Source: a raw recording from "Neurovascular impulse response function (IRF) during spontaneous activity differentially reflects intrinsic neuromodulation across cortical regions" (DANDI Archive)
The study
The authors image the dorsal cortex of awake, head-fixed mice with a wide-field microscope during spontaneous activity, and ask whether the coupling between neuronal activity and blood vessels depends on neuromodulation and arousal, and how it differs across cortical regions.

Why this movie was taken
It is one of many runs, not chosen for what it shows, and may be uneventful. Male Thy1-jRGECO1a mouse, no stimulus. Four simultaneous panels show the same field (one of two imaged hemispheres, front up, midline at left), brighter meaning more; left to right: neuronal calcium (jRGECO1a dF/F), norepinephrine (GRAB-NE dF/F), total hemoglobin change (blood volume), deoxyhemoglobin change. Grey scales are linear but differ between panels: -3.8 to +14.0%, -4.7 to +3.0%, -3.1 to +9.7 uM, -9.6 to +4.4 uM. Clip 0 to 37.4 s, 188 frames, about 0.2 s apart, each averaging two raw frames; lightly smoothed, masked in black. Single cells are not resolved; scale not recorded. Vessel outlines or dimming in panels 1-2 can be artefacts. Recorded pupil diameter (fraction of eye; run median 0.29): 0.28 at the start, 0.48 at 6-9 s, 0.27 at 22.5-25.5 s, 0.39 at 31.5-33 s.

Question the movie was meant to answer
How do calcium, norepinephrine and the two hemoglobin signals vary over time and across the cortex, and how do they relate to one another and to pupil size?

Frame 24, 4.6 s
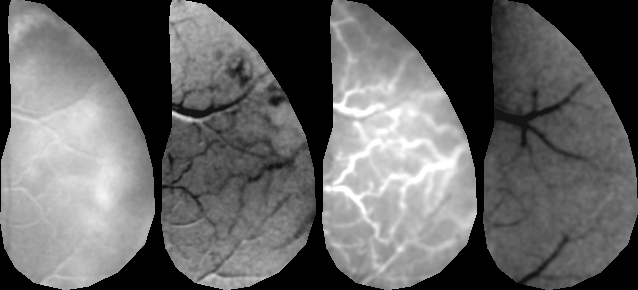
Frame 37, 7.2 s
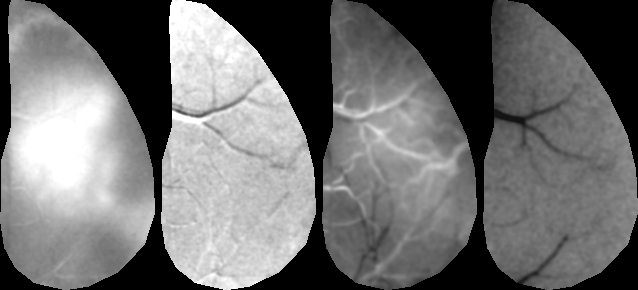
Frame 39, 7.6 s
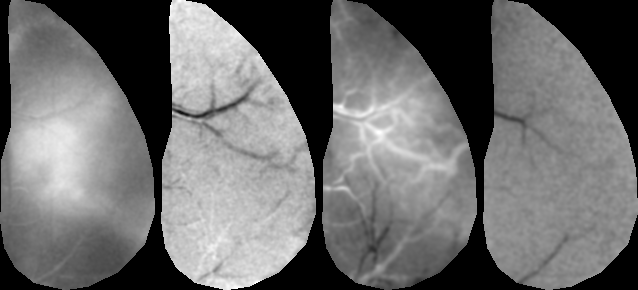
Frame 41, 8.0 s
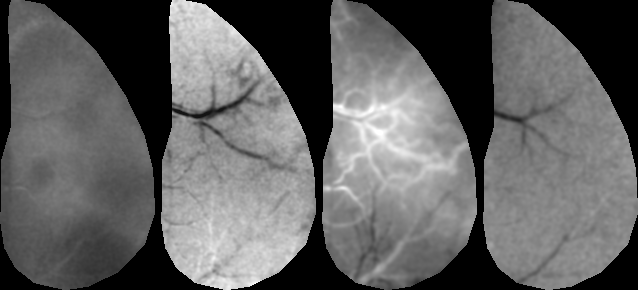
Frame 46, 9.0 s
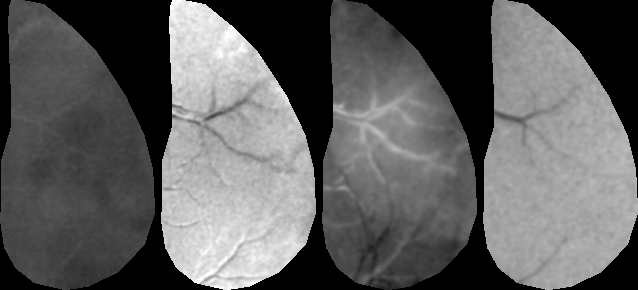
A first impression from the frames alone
Blood volume falls during sustained high calcium, and the strongest calcium peak gives a smaller arteriolar response than a later, weaker burst. Seen: arterioles are very full at 4.6-5.2 s, then visibly narrow or empty by 7.2 s, although calcium over the field never drops below about 6% (notes) and is at its most intense at 7.2 s. The response that follows at 8.0 s is modest in the winding arterioles. The 33.0 s response fills them much more strongly after a visibly weaker calcium peak (32.2 s). Inference: the one-second lag used in the summary does not easily explain 5.2-7.2 s, because calcium one second earlier was still high. The gain from calcium to blood volume therefore seems lower in the episode where GRAB-NE is highest, as noradrenergic constriction would predict. Alternatives are adaptation after several seconds of drive, a slow vascular undershoot, residual dilation at 32 s, or Thy1 calcium missing interneurons that drive vessels.

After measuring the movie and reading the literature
Blood volume falls while neurons stay active
In one episode in an awake mouse, the surface arteries of the cortex emptied again while nearby neurons were still highly active, which a simple fixed activity-to-blood rule does not predict; the cause is untested here, and the study's own summary already reports this kind of mismatch in high arousal.

What came out against the norepinephrine idea first. If norepinephrine constricted the vessels, it should lead the fall. Earlier norepinephrine helped predict held-out blood volume in only 3 of 10 folds over five movies, usually with the wrong sign, and blood volume led the sensor by a frame in 5 of 5, as absorption contamination would. Residuals do not follow pupil. Burst gain does not consistently follow norepinephrine. Blockers, raw reflectance and the full run could not be tested.

What is seen. During one episode of strong calcium, cortical blood volume peaked at 5.0 s and lost two thirds by 7.4 s, while mean calcium stayed near 7-9%. All 19 arteriole segments fell, and their contrast against surrounding tissue halved, so the vessels themselves emptied. In the same way, blood volume fell by about half its range inside a high-calcium period in 2 of 5 other movies, from two other mice; one movie was partial and two showed nothing. A later, weaker burst filled the arterioles more at 33 s, again in 19/19 segments, but that is one pair of bursts in one animal. The first reader was wrong on two points: the cortex-wide calcium maximum is at 3.2-3.4 s and preceded the largest blood response, and the sensor peaks at 9.6 s, not in the episode named.

What is inferred. One fixed calcium response fits this clip (R2 about 0.82) but misses 7.4 s by 2 uM, its most negative residual; undershoot, nonlinearity and adaptation do not mend it. Some second influence is likely. Its identity is untested: norepinephrine, vasomotor rebound and unseen constricting interneurons remain. Whether gain changed cannot be told. Hand-set troughs give equal gain, but an automatic finder gives 0.31-2.34 across five bursts.

Could the processing make it? Two-frame averaging and smoothing cannot make a fall lasting 2.4 s across a vessel tree, and clipping hides part of it. Vessel-slope calcium correction would strengthen it. The authors' unknown norepinephrine correction could make much of the anti-correlation. The clip was drawn from the half of the run with most pupil change, so high-arousal episodes are favoured.

Known results. The archive abstract already states that the calcium response fails in high arousal and that adding norepinephrine restores prediction. The nearest paper opened, PMC10923894, shows two-way noradrenergic effects on evoked hyperaemia. What is left is a single-episode illustration, so I score it low.

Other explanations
1. Burst on a falling baseline (for the 7.2 vs 32 s contrast): the later response peaks higher because it starts higher (trough 4.00 vs 3.02 uM, calcium step 3.28 vs 2.55). About 60%; rests on hand-set troughs and the automatic finder did not reproduce it.
2. Post-dilation rebound, vasomotor oscillation (HbT peaks near 2.4, 5.0, 8.0 s) or constricting interneurons unseen by Thy1 calcium: about 35% for the fall. For: stimulus-evoked undershoot in print (PMC12604857). Against: the fitted undershoot is zero in main. One episode cannot separate it from norepinephrine.
3. Adaptation to prolonged drive: R2 0.82 to 0.83, 7.4 s still 4.1. About 10%.
4. Haemoglobin contamination of panel 2: about 85% present; undermines the NE evidence, cannot make the HbT fall.
5. Motion, clipping, display: clipping works against the effect; vein-edge dipoles at 7.2 s do not track NE (r about 0.05). Under 5%.

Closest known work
Nearest: dandiset 001211 record (opened): same animals, sensors and claim, over many runs; here one episode. The full paper was not available.
Nearest opened paper: PMC10923894 (passages read): awake mouse barrel cortex; ablating noradrenergic neurons both attenuates and enhances evoked hyperaemia. Differs: stimulus-evoked, two-photon, no NE sensor, no spontaneous episode.
PMC12604857 (passages read): type-I nNOS ablation abolishes the post-stimulus blood-volume undershoot and reduces responses to prolonged stimulation; a non-noradrenergic route.
PMC12516802 (passages read): review, NE constriction redistributing flow.
PMC3519408 (Bekar 2012; could not be opened): known only through citations.
PMC7758068 (abstract only): coupling depends on arousal, mainly sleep.
Left as new: only this single-episode description.

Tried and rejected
Display clipping as cause (wrong direction). Diffuse crosstalk as cause of the fall (arteriole excess halves). Slow undershoot (zero in the main fit). Power-law and adapting gain. Pupil as predictor of residual. Past NE (3/10 folds, wrong sign in 8/10). Motion as source of NE brightening. My own equal-gain claim: withdrawn as a general statement after a check. Calcium over-correction: applying the vessel slopes of a check to a check values would lower calcium by about 0.85% at 5.0 s but 0.15% at 7.2 s, so it strengthens the mismatch. Limits: calcium before the clip unknown (padded); 8-bit values; NE correction from vessel contrast; calcium-only fits in other2, other3, other4 and the ACh movie are poor (R2 0.01-0.31), so the IRF test was informative only in mouse Thy1_280.

